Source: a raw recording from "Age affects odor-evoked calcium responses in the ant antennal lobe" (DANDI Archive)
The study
The authors image the antennal lobe of living clonal raider ants (Ooceraea biroi) by volumetric two-photon microscopy and ask whether odour coding differs between young, nurse-like workers (about two weeks) and older, forager-like workers (about two months). Ants receive one of five general odorants, one of two alarm pheromones, or paraffin oil solvent.

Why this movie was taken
It is one trial of many across ages, odours and concentrations (3% or 48%), not chosen for what it shows. A 60-day-old clonal line B worker gets 48% isopropanol, a general odorant, triggered from 2.4 to 7.4 s. GCaMP6s reports calcium in Orco-positive olfactory sensory axons in the glomeruli. Right antennal lobe; up is lateral, right anterior. Top row: mean of 4 planes 25-70 µm deep; bottom: 4 planes 85-130 µm deep. Left: fluorescence, contrast set per row. Right: dF/F against the first 3 volumes (dark grey no change, brighter a rise, black a fall). 40 volumes, 1.21 s apart, 0-47.18 s; 0.385 µm per pixel. Only 8 of 33 planes are used, so some glomeruli are missed. Planes are aligned in x and y only: depth shifts can give flicker or mottling, and bleaching slow dimming.

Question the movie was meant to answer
Does calcium in the sensory axons change around the isopropanol stimulus in this older ant, and if so where, when and for how long?

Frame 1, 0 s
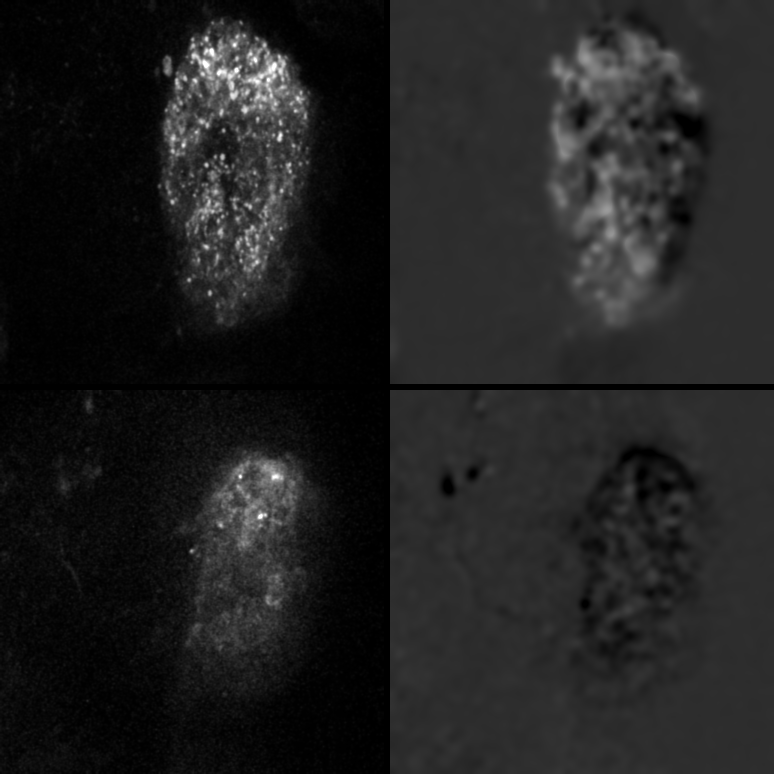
The antennal lobe is the ant's first olfactory relay, seen here through the axon terminals of its Orco-positive sensory neurons. In insects generally, each such neuron pairs one tuned odorant receptor with the co-receptor Orco to form a cation channel in the antenna. Neurons sharing a receptor usually converge on one glomerulus, where they contact projection and local neurons; clonal raider ants have about 500 glomeruli. When odour opens the channels, spikes reach the terminals, calcium enters and GCaMP6s brightens, so the reporter shows sensory input to the lobe, not its output. Isopropanol will test which glomeruli an older, forager-age worker recruits, and for how long.

The lobe is now at rest, before the odour. Its superficial axons form a dense, punctate neuropil, strongest laterally, and the puncta are probably axon swellings or terminals. The deeper neuropil is dimmer and more diffuse, with faint rounded outlines that may be glomeruli. This resting signal reflects reporter abundance as well as calcium. The superficial lobe already reads patchily above baseline while the deep lobe reads below it; because this volume is part of that baseline, and the mottling is fine and widespread, a small depth shift is likelier than spontaneous firing. A real response should instead fill discrete glomeruli after 2.4 s.

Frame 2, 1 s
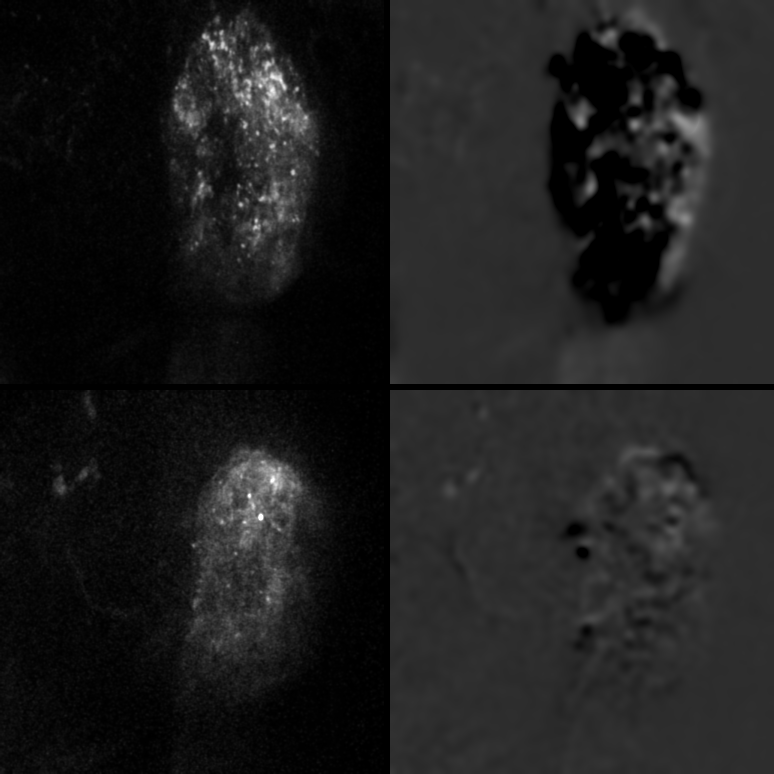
The antennal lobe has probably moved in depth rather than changed its activity, and the odour has not yet started. Across the lateral, posterior and medial parts of the superficial lobe, many axon puncta vanish and dark gaps open between those that remain, while neuropil along the anterior edge brightens. Silencing of the terminals, for example by GABA-releasing local neurons, could lower calcium. It should dim the same puncta in place, though, not replace one arrangement with another and alter the lobe's outline. The more diffuse texture and faint tissue now visible medial to the lobe resemble the deeper planes, so the brain may have shifted toward the objective, perhaps through muscle or gut movement.

The deep lobe keeps its outline and changes much less, rising only slightly and patchily. The planes of one volume are scanned in turn, so a movement shorter than about a second could displace the brain while the superficial planes were scanned and spare the deep ones. This strengthens the earlier depth-shift reading. Both positions enter the baseline, so a return of the superficial axons to their first position could mimic an odour response.

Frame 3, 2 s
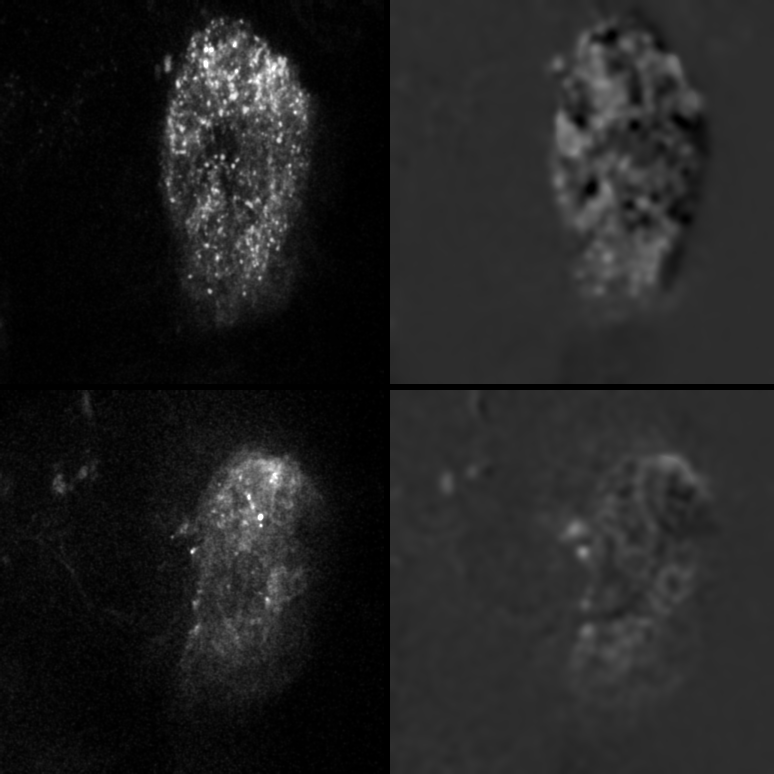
The superficial lobe has most likely returned close to its original depth, so this is probably the rebound predicted earlier rather than a response to isopropanol. The dense field of axon puncta refills the lateral, posterior and medial lobe, while the anterior edge that had brightened falls below baseline and the faint tissue medial to the lobe fades. Such a near mirror-image reversal within one volume fits a brief brain movement better than calcium entering selected terminals.

In the deep lobe, two spots on the posterior edge that had dimmed now reappear, and the medial neuropil rises weakly. A faint rounded outline emerges anteriorly, perhaps a glomerulus moving into the sampled planes, but its ring-like, mottled change is not a convincing filling with calcium.

This volume begins at about the odour trigger, leaving little time for odour delivery, axonal firing and the slow rise of GCaMP6s. A recruited glomerulus should brighten and stay bright over the next volumes.

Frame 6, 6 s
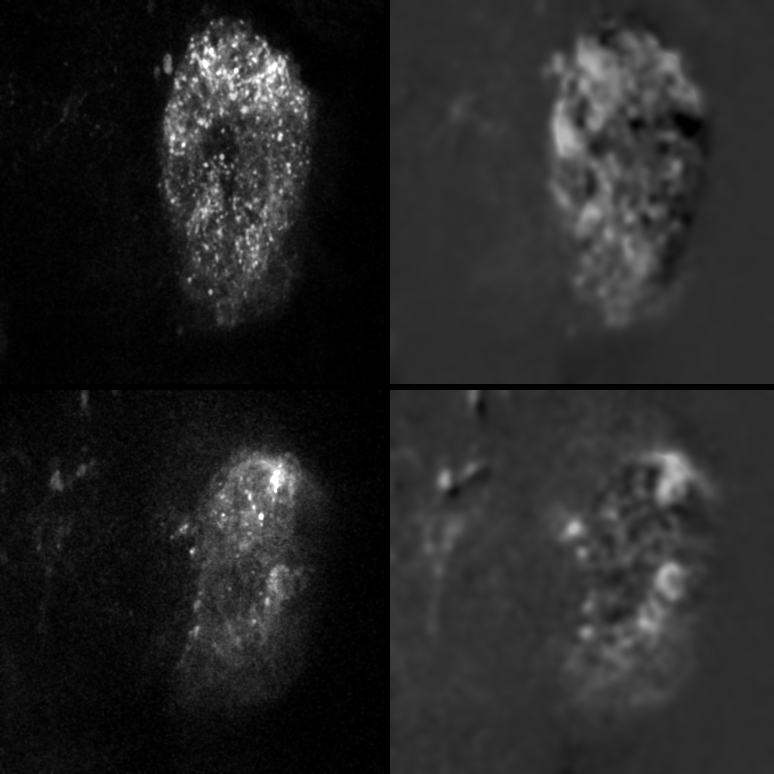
Isopropanol is now probably driving calcium into a small set of Orco-positive terminals, about 3-4 s after the trigger. In the deep lobe, a compact anterolateral patch and a glomerulus-sized anterior ring rise faintly at about 5 s and clearly by 6 s, joined by smaller patches just medial to the ring. The raw signal also strengthens there, while much of the central neuropil stays near or below baseline. This local, accelerating rise fits receptor-driven firing, delayed by odour delivery and slow GCaMP6s. The ring shape does not count against it: in honeybees, sensory axons end in the outer cortex of most glomeruli and leave the core free (PMC3807565), so a recruited ant glomerulus could look hollow.

A superficial patch on the posterior margin brightens in step with the deep sites. Its raw signal is now about a quarter above its level at 0 s, although the superficial axons lie in almost the same position as then, so it is probably a third recruited territory rather than mottling.

Movement still contributes elsewhere. The thin lateral rim was already bright by 4 s, and faint branches appear posterior to the lobe. Lasting signal followed by decay would support a response.

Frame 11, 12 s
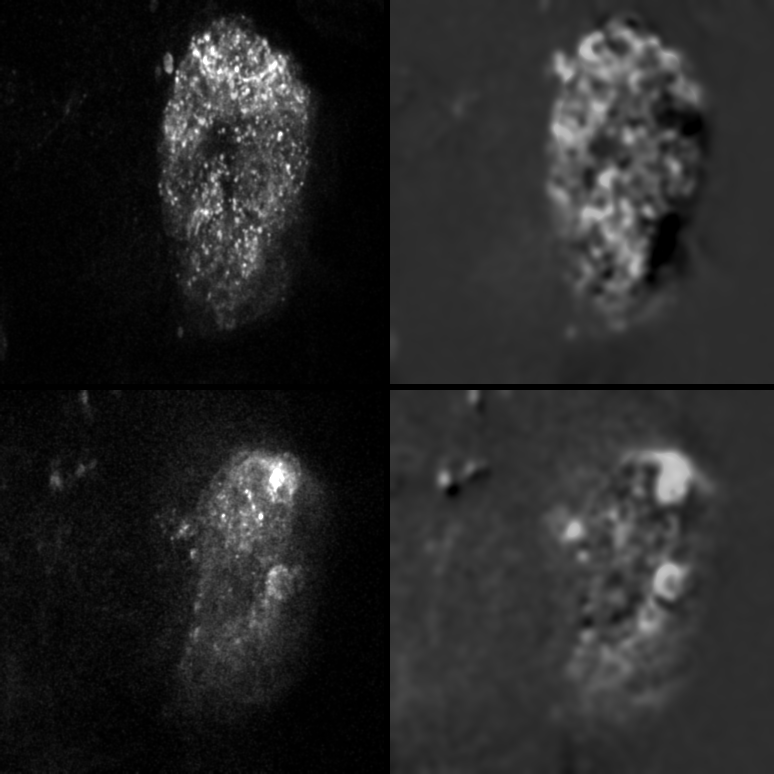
Three territories of Orco-positive terminals now hold high calcium beyond the end of the odour pulse at 7.4 s, which strongly favours a response to isopropanol. In the deep lobe, the anterolateral patch fills into a compact domain by 8 s, strengthens to about 10 s and stays near that level at 12 s. The anterior ring also brightens and persists, keeping a dimmer core consistent with rind-restricted axon endings. Smaller patches medial to it are strongest around 7-8 s, then weaken. Lingering odour, continued axonal firing and slow calcium or GCaMP6s decay could all prolong the signal; the reporter cannot separate them.

The superficial patch on the posterior margin follows a similar but shorter course. It peaks near 8 s, about 40% above its level at 0 s, and is already falling by 12 s. The superficial lobe keeps nearly its 0 s position up to 8 s, so movement explains this smooth rise poorly, and a recruited superficial glomerulus is likelier.

The lobe still shifts slightly, as faint branches posterior to it fade. The superficial anteromedial dark zone deepens at 10 s, weakens at 11 s and returns at 12 s, more like movement than inhibition.

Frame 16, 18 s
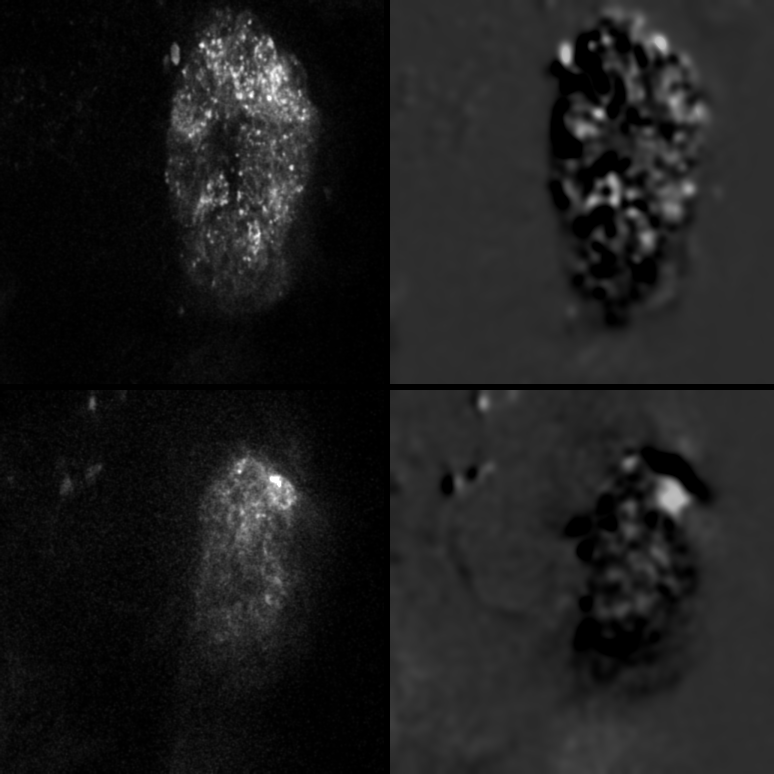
The recruited Orco-positive terminals slowly lose calcium until about 17 s, almost 10 s after the pulse; then the brain moves abruptly. From 12 to 17 s the anterolateral patch stays bright but loses about a quarter of its rise, most clearly on its medial side, and the anterior ring loses less. The superficial posterior patch falls faster, to about a third of the rise it had at 12 s. Such a gradual, local fall fits firing that has ended or is adapting while calcium is cleared, although small depth shifts add uncertainty.

At 18 s, within one volume, superficial puncta vanish, dark gaps open and the medial outline contracts, as at 1 s. This time the deep lobe also narrows and its posterior-edge spots disappear. Synchronous inhibition would not rearrange anatomy this way; muscle or gut movement is more likely. The lateral rim turns negative, supporting a positional origin, while a compact patch just medial to it stays bright, probably the same recruited terminals still active. The ring's loss cannot be read as calcium recovery.

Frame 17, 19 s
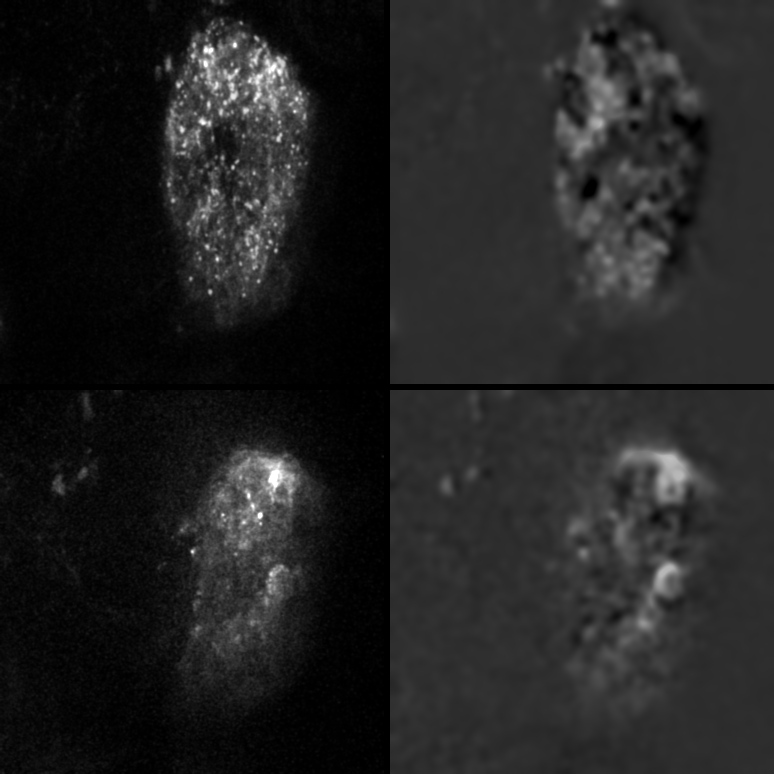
The lobe has largely moved back, and both deep groups of Orco-positive terminals probably still hold raised calcium, nearly 12 s after the pulse ended. In the deep lobe, the anterior ring reappears within one volume at its former site, again with a dimmer core, and a smaller patch returns just medial to it. The anterolateral patch stays bright throughout, now with a small dim centre. A sudden new burst of firing could also restore the ring, but the posterior-edge spots and superficial puncta return at the same moment, so the ring was more likely displaced from the sampled planes at 18 s than silenced.

The superficial lobe now closely matches its position at 2 s, with a dark anterior edge and mottled rises medially and posterolaterally, so this volume is a fair comparison with one taken before the response. The superficial posterior patch is back at its 2 s level, so its calcium has probably recovered. The anterolateral patch and the ring still read roughly 45% and 35% above their 2 s levels. The deep lateral rim turns from negative to positive and the deep match is looser, so those figures may be somewhat inflated by depth.

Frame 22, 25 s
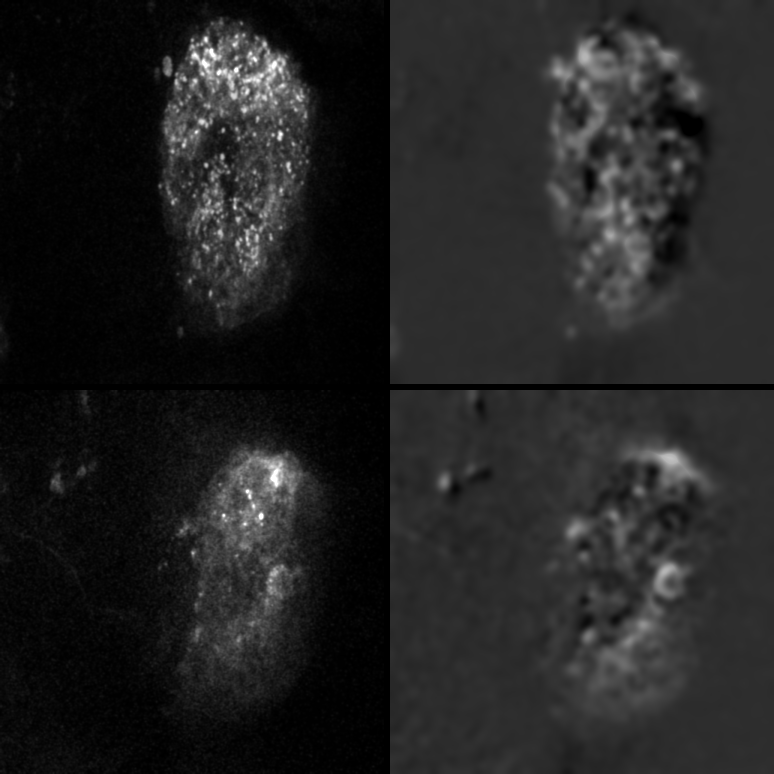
The anterolateral group of Orco-positive terminals goes on losing calcium about 18 s after the pulse, while any further decline in the anterior group is probably masked by position. In the deep lobe, the anterolateral patch shrinks steadily, continuing the fall under way since about 10 s, until its medial part reads only a little above baseline and mainly the lateral rim stays bright. A smooth decline like this fits slow calcium clearance after firing ends. The anterior ring keeps its site and dim core, only slightly weaker than at 19 s. The two groups need not recover at different speeds, however: the medial deep lobe has brightened since 19 s, so the same shift may hold the ring up.

Branches posterior to the lobe now show paired rises and falls, as displaced structures would, and the superficial lobe settles into a new stable mottling with a dark anterior edge. A dark-cored outline shows at its posterolateral margin, as it did faintly at 0 s, so it is probably resting anatomy. The superficial posterior patch remains at its pre-odour level.

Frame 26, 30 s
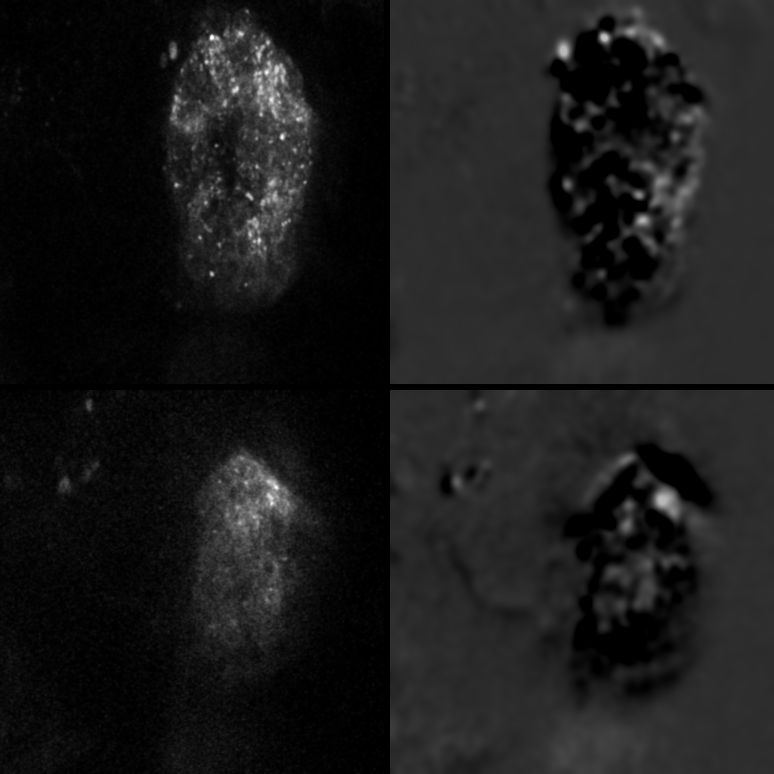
The antennal lobe most likely holds a near-steady position until 29 s, then moves abruptly for a third time. Up to then, the anterior ring of Orco-positive terminals keeps its site and dim core, weakening at most slightly, almost 22 s after the pulse. That could be very slow calcium recovery, but so little decay also fits a glomerulus displaced into the sampled planes. The medial part of the anterolateral patch meanwhile reaches baseline, so its calcium has probably almost recovered.

At 30 s, within one volume, superficial puncta vanish except toward the anterior edge, the deep lobe narrows and the ring disappears. A thin branch posterior to the lobe is lost too, and faint tissue appears medially, as at 1 s, so movement explains this better than synchronous inhibition.

A compact patch reappears just medial to the darkened anterolateral rim, as at 18 s, but it is only about half as large and its raw signal is weaker. Displacement probably helps to expose it. Its shrinkage between two similar excursions nevertheless fits calcium declining there, and supports the reading that these terminals were still active at 18 s.

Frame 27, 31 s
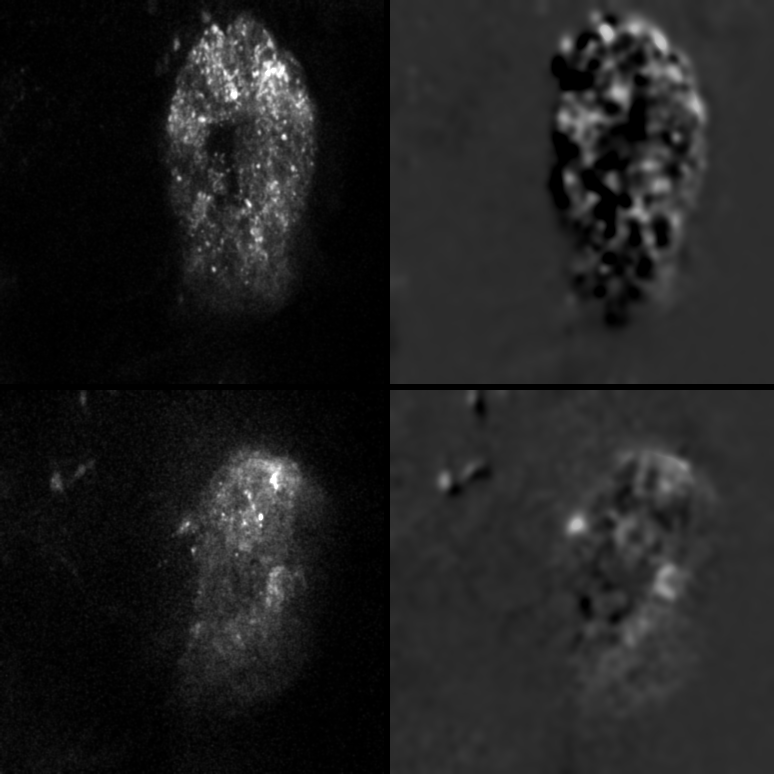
The deep lobe moves back within one volume, as at 19 s, and the anterior Orco-positive terminals again read high about 24 s after the pulse. Its outline widens, a posterior-edge spot returns and the anterior ring reappears at its site, now open on one side but still with a dim core. Renewed firing is unlikely to restore the ring and the surrounding anatomy together, so the ring was displaced at 30 s. Its return still cannot separate slow calcium clearance from a depth offset.

The compact patch medial to the anterolateral rim vanishes with the return, leaving only a weak, diffuse rise. At 19 s a similar return left this territory bright, which modestly favours real calcium decline there.

The superficial lobe lags behind. Its puncta refill only partly, the posterior margin is still dark and the anterior edge is mostly raised, so it remains largely displaced. Because the planes of a volume are scanned in turn, the brain could have settled back partway through this one. Posterior branches still show paired rises and falls. A faint deep central ring is probably a displaced glomerular outline, not a new response.

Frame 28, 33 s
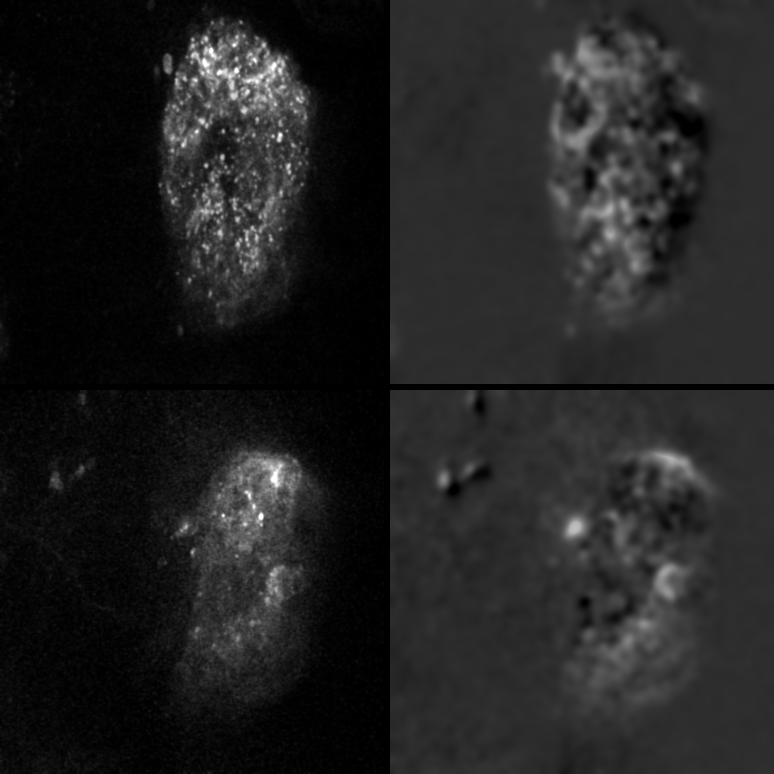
The antennal lobe probably completes its return within one volume, settling close to its pre-30 s position rather than responding again. The superficial lobe refills with axon puncta down to its medial end, while its anterior edge flips from mostly raised to below baseline, as after the 19 s return. The ring with a dark core at the posterolateral margin is back. It resembles a recruited glomerulus, but the same outline was there before 30 s and returns with the lobe's position, about 25 s after the pulse, so it is more likely glomerular anatomy brought back into the sampled planes.

In the deep lobe, the anterior Orco-positive terminals still read high as a crescent around a dim core, so slow calcium clearance and depth offset remain unseparated. The lateral rim sharpens into a bright arc, but the anterolateral territory beneath it is mottled near baseline. At 19 s a similar rim and dark anterior edge accompanied a bright patch, which strengthens the case for real calcium decline there, though the positions need not match exactly. The medial rise is diffuse and probably positional.

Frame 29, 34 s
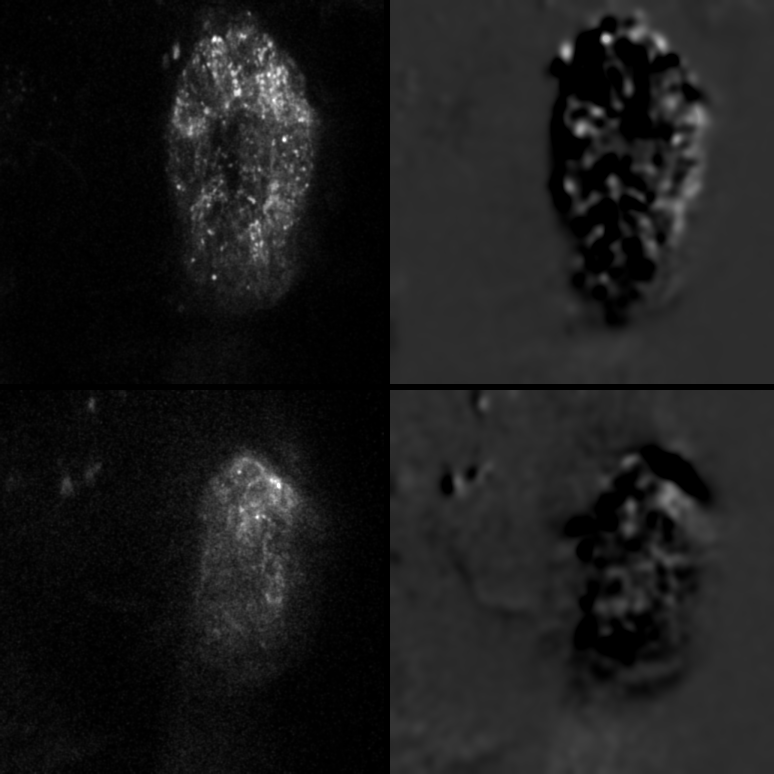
The antennal lobe makes a fourth abrupt movement, so the widespread signal loss is probably displacement rather than silencing of Orco-positive terminals. Within one volume, superficial puncta thin out and dark gaps open across the lateral, posterior and medial lobe, while the anterior edge flips from below to above baseline. Faint tissue shows medially, as at 1, 18 and 30 s, and the deep lobe narrows and loses its posterior-edge spot, as at 18 and 30 s. The posterolateral ring breaks up with the movement, which supports reading it as an outline that depends on position. Because the first such movement preceded the odour, isopropanol is not needed to cause them; muscle or gut activity is a likely source.

The anterior crescent drops to mottling near baseline, leaving only a narrow, faint outline there, so its loss is not calcium recovery. A patch again brightens just medial to the darkened lateral rim, but it is smaller and fainter than at 18 or 30 s. The contrast left is probably partly positional, while the stepwise loss across similar excursions fits declining calcium in the anterolateral terminals.

